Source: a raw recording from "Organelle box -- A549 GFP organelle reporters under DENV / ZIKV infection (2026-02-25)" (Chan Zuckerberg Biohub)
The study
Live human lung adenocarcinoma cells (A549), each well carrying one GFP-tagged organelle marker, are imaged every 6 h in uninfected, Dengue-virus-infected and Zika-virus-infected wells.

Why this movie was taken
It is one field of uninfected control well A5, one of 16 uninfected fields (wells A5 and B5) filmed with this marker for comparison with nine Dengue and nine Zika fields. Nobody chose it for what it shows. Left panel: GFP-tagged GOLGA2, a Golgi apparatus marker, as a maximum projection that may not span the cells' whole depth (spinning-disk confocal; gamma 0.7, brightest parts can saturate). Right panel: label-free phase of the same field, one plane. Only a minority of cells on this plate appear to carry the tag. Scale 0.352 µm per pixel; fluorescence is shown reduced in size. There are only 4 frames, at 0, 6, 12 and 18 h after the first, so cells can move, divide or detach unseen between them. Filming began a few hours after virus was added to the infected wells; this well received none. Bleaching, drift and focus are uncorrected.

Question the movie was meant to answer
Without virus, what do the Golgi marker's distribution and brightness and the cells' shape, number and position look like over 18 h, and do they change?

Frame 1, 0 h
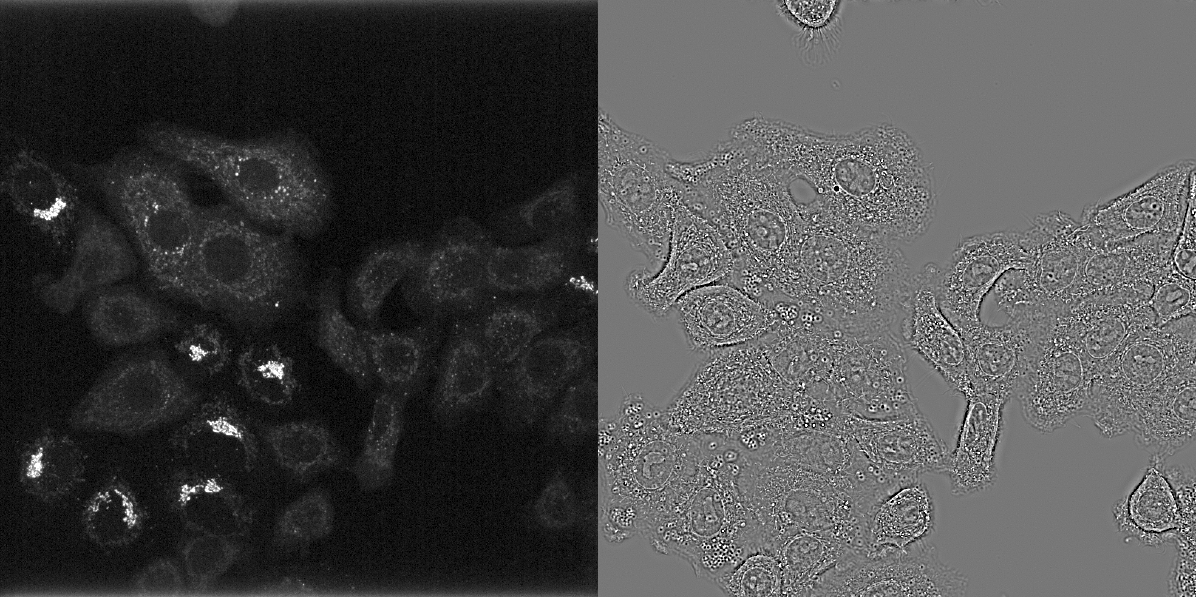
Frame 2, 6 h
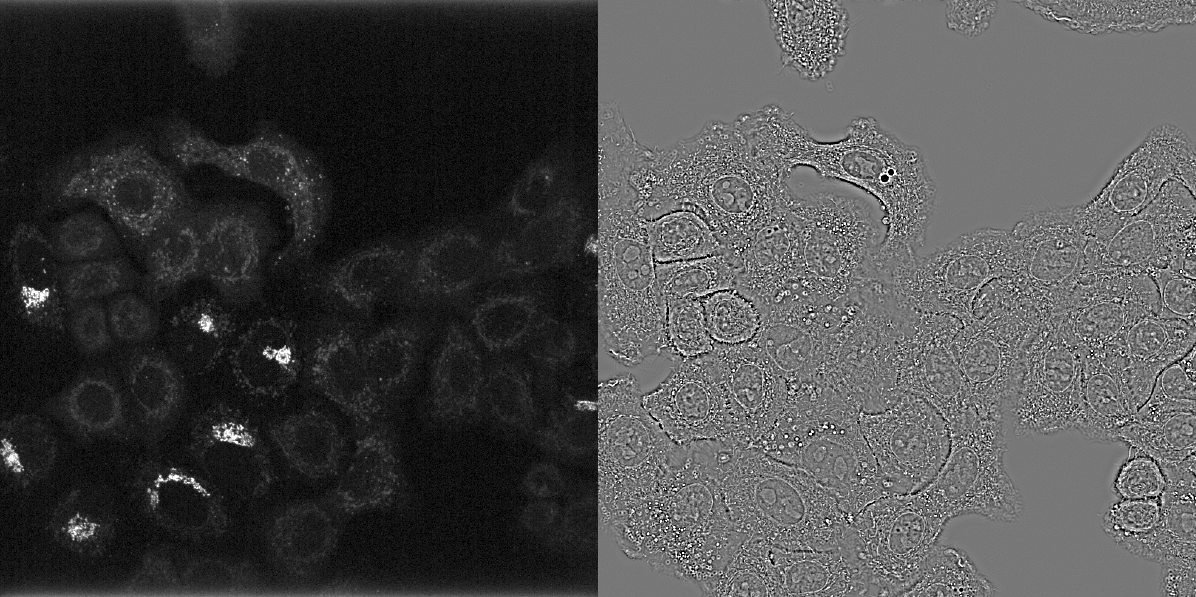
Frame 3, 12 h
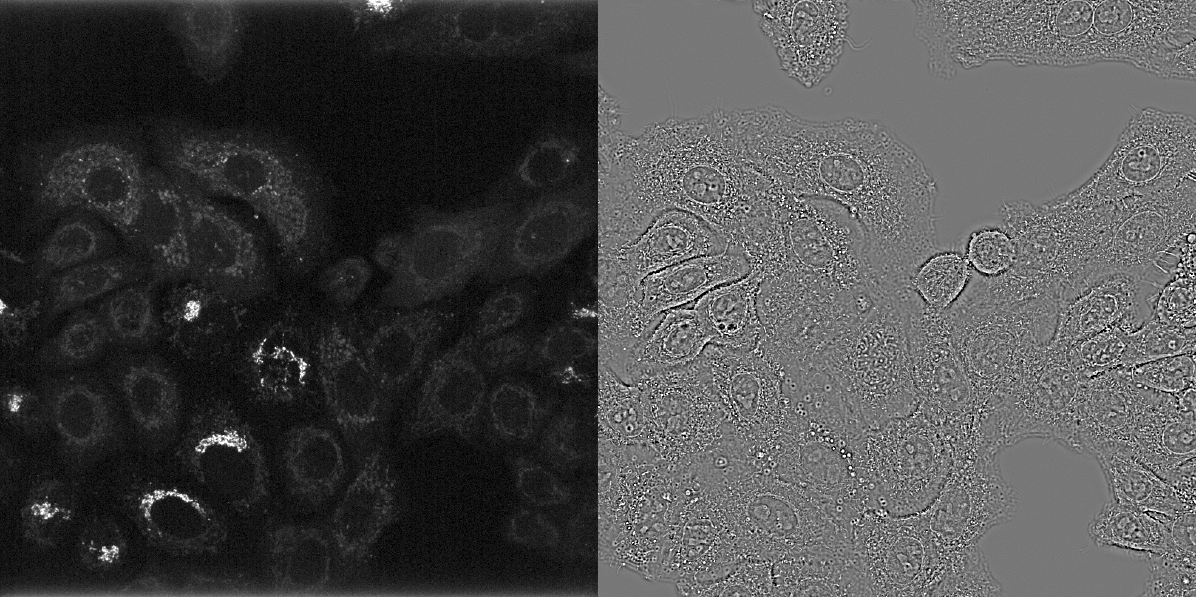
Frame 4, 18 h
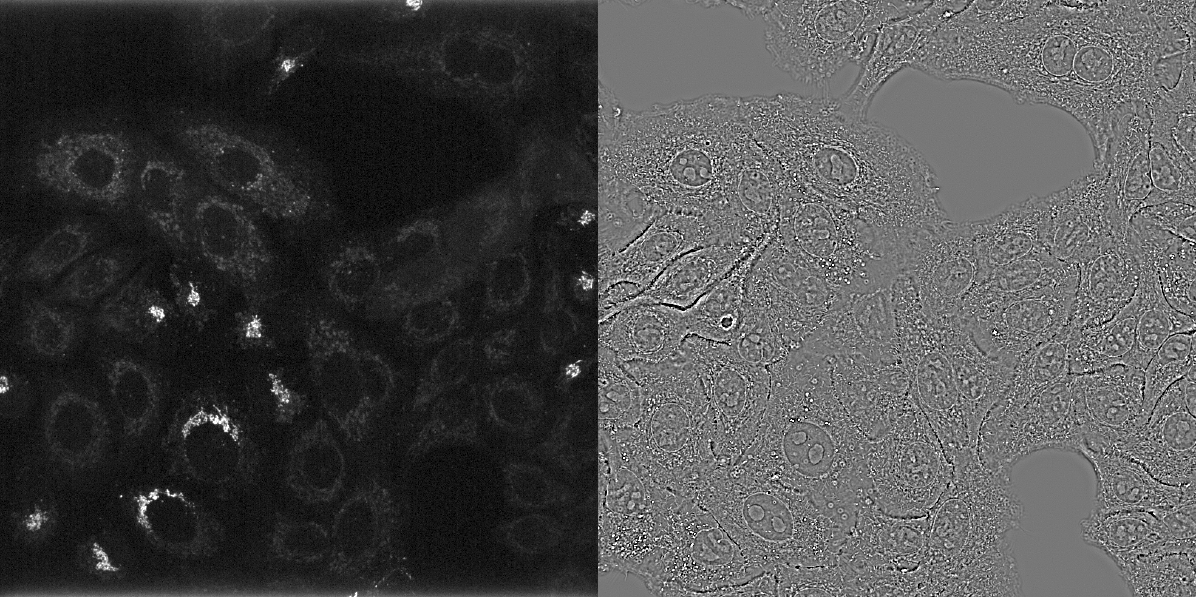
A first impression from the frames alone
GOLGA2 ribbon opens into a broken ring over a mottled nucleus, then two compact patches flank the site. Frames: two linked clumps at 6 h become beads and short strands around and apparently over the nucleus at 12 h. By 18 h two patches lie on either side, and earlier measurements put their summed signal near that of the ring. Known: mammalian Golgi ribbons unlink before mitosis and re-form in daughters. Inference: a G2 or prophase cell was caught and then divided. An uninfected cell can therefore show a dispersed pattern that could be scored as viral Golgi damage.

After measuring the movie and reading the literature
Golgi ring around nucleus, then two patches
In one uninfected lung cancer cell the compact Golgi apparatus becomes a broken ring around and apparently over the nucleus at 12 h, and two compact patches stand at the site at 18 h, most simply because the cell divided, although no frame shows the division itself.

The tests that would settle this come first. There is no DNA or cell-cycle marker and no frame between 12 and 18 h, so division and stage cannot be shown. Two tests came out unhelpful: nuclear texture is not unusual, and the patches' summed signal matches the ring no better than most pairs of compact patches would (71% pass).

The observation itself is clear in one cell. Its GOLGA2 patch is compact at 0 and 6 h (rms radius 2.9 and 3.1 µm), spreads at 12 h to 7.5 µm in 11 pieces around an oval that looks mottled, and is followed at 18 h by two patches of 2.4 and 3.3 µm. Those patches are the nearest objects to the ring, 47 and 31 px away, with nucleus-like ovals beside them.

Division is the simplest reading, about 0.88. In this group two tagged patches become four, so the upper neighbour probably divided too. In all, five apparent one-to-two splits were seen (three here, two in ZIKV_2), and only this one had a ring in the frame before. With 6 h gaps, a short ring stage would often be missed, but the count is no evidence that a ring precedes every split.

One neighbour speaks against a simple rule. The lower-left cell has a broken arc at 0 h (5.8 µm), one compact patch at 6 h (3.3 µm), and two patches by 12 h. A spread Golgi can therefore re-gather before any split. Wide ribbons in two other cells, and a large cell in well B5, stay spread without dividing. Tagged patches also enter from the field edges, so an outside source for a patch is unlikely here but not excluded.

Maximum projection cannot tell above from beneath the nucleus, and a shell can look like a ring. Reduced size and threshold can break faint links, so 'unlinked' is not shown. Sparse frames could make two unrelated events look like one. None of these readily turns a 3 µm patch into a 7.5 µm ring while neighbouring ribbons stay sharp.

The sequence is already published in RPE1 cells with proper markers (PMC7290758), including a brief re-gathering before nuclear envelope breakdown. What is left is an A549 example. That uninfected cells can show spread Golgi is seen in this sample; that such cells would be mis-scored as virus-damaged was not tested. The report that Dengue and Zika widen GM-130 staining makes the caution reasonable.

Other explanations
1. Reversible spreading without division at this step, the second patch coming from elsewhere: about 0.09. For: the lower-left cell has a broken arc at 0 h (rms 5.8 µm, 5 pieces), one compact patch at 6 h (3.3 µm), and two patches only at 12 h, so an arc can re-gather without splitting within 6 h. Tagged patches also enter at the top and right edges between 12 and 18 h, and a left-edge patch seen at 6 h lies at the border at 12 h. Matched single patches moved up to 87 px in 6 h, so a 64 px arrival from the upper neighbour is not excluded by distance alone. Against: that neighbour has its own two patches at 13 and 36 px, and the ring pair lies over 200 px from any edge.
2. Stress or dying cell: about 0.02. Two compact patches follow. In ZIKV_2, two spreading cells lose signal in fixed discs (78.7k to 32.2k; 56.9k to 10.9k), but two cells set no rule.
3. Focus, drift or display artefact: about 0.01; neighbouring ribbons stay sharp in the same frame.
4. S-phase or G2 spreading rather than prophase: compatible with division, not a rival to it; wide ribbons A and B persist without dividing.

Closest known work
PMC7290758 (opened): nearest. RPE1 cells: compact Golgi in G1, around the nucleus in S/G2, above and below it in prophase, a brief re-gathering at the centrosomes before nuclear envelope breakdown, compact after division. Same sequence; there with cell-cycle markers and dense 3D live imaging, here A549, GOLGA2, four frames. Left as new: only an example in A549.
PMC4679863 (opened): review of G2 unlinking, mitotic fragmentation and re-formation in daughters.
PMC10941482 (opened): G2 unlinking needed for spindle and cytokinesis.
PMC9263219 (opened): review of ribbon partition.
PMC12617404 (opened): GM130 profiling, relatively dispersed Golgi in late G2.
PMC8648732 (opened): Dengue/Zika widen GM-130 staining in BHK-21, Vero and mosquito cells; passages read do not discuss mitotic confusion.
PMC13648722 and PMC8834581 (opened): passages read do not bear closely.

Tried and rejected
Signal conservation as evidence of division: fails its null, 71% of compact pairs pass.
Nuclear texture and nucleolus-scale blob tests for prophase: no outlier, and no confirmed prophase cell as positive control.
Interior-pixel test for beads over the nucleus: not distinctive.
My earlier statement that all other tagged cells are accounted for: withdrawn; patches enter at the edges.
uninfected1_8 top cell as a second case: edge-cut and ambiguous.
Rates over all 34 fields: not testable with five other movies.

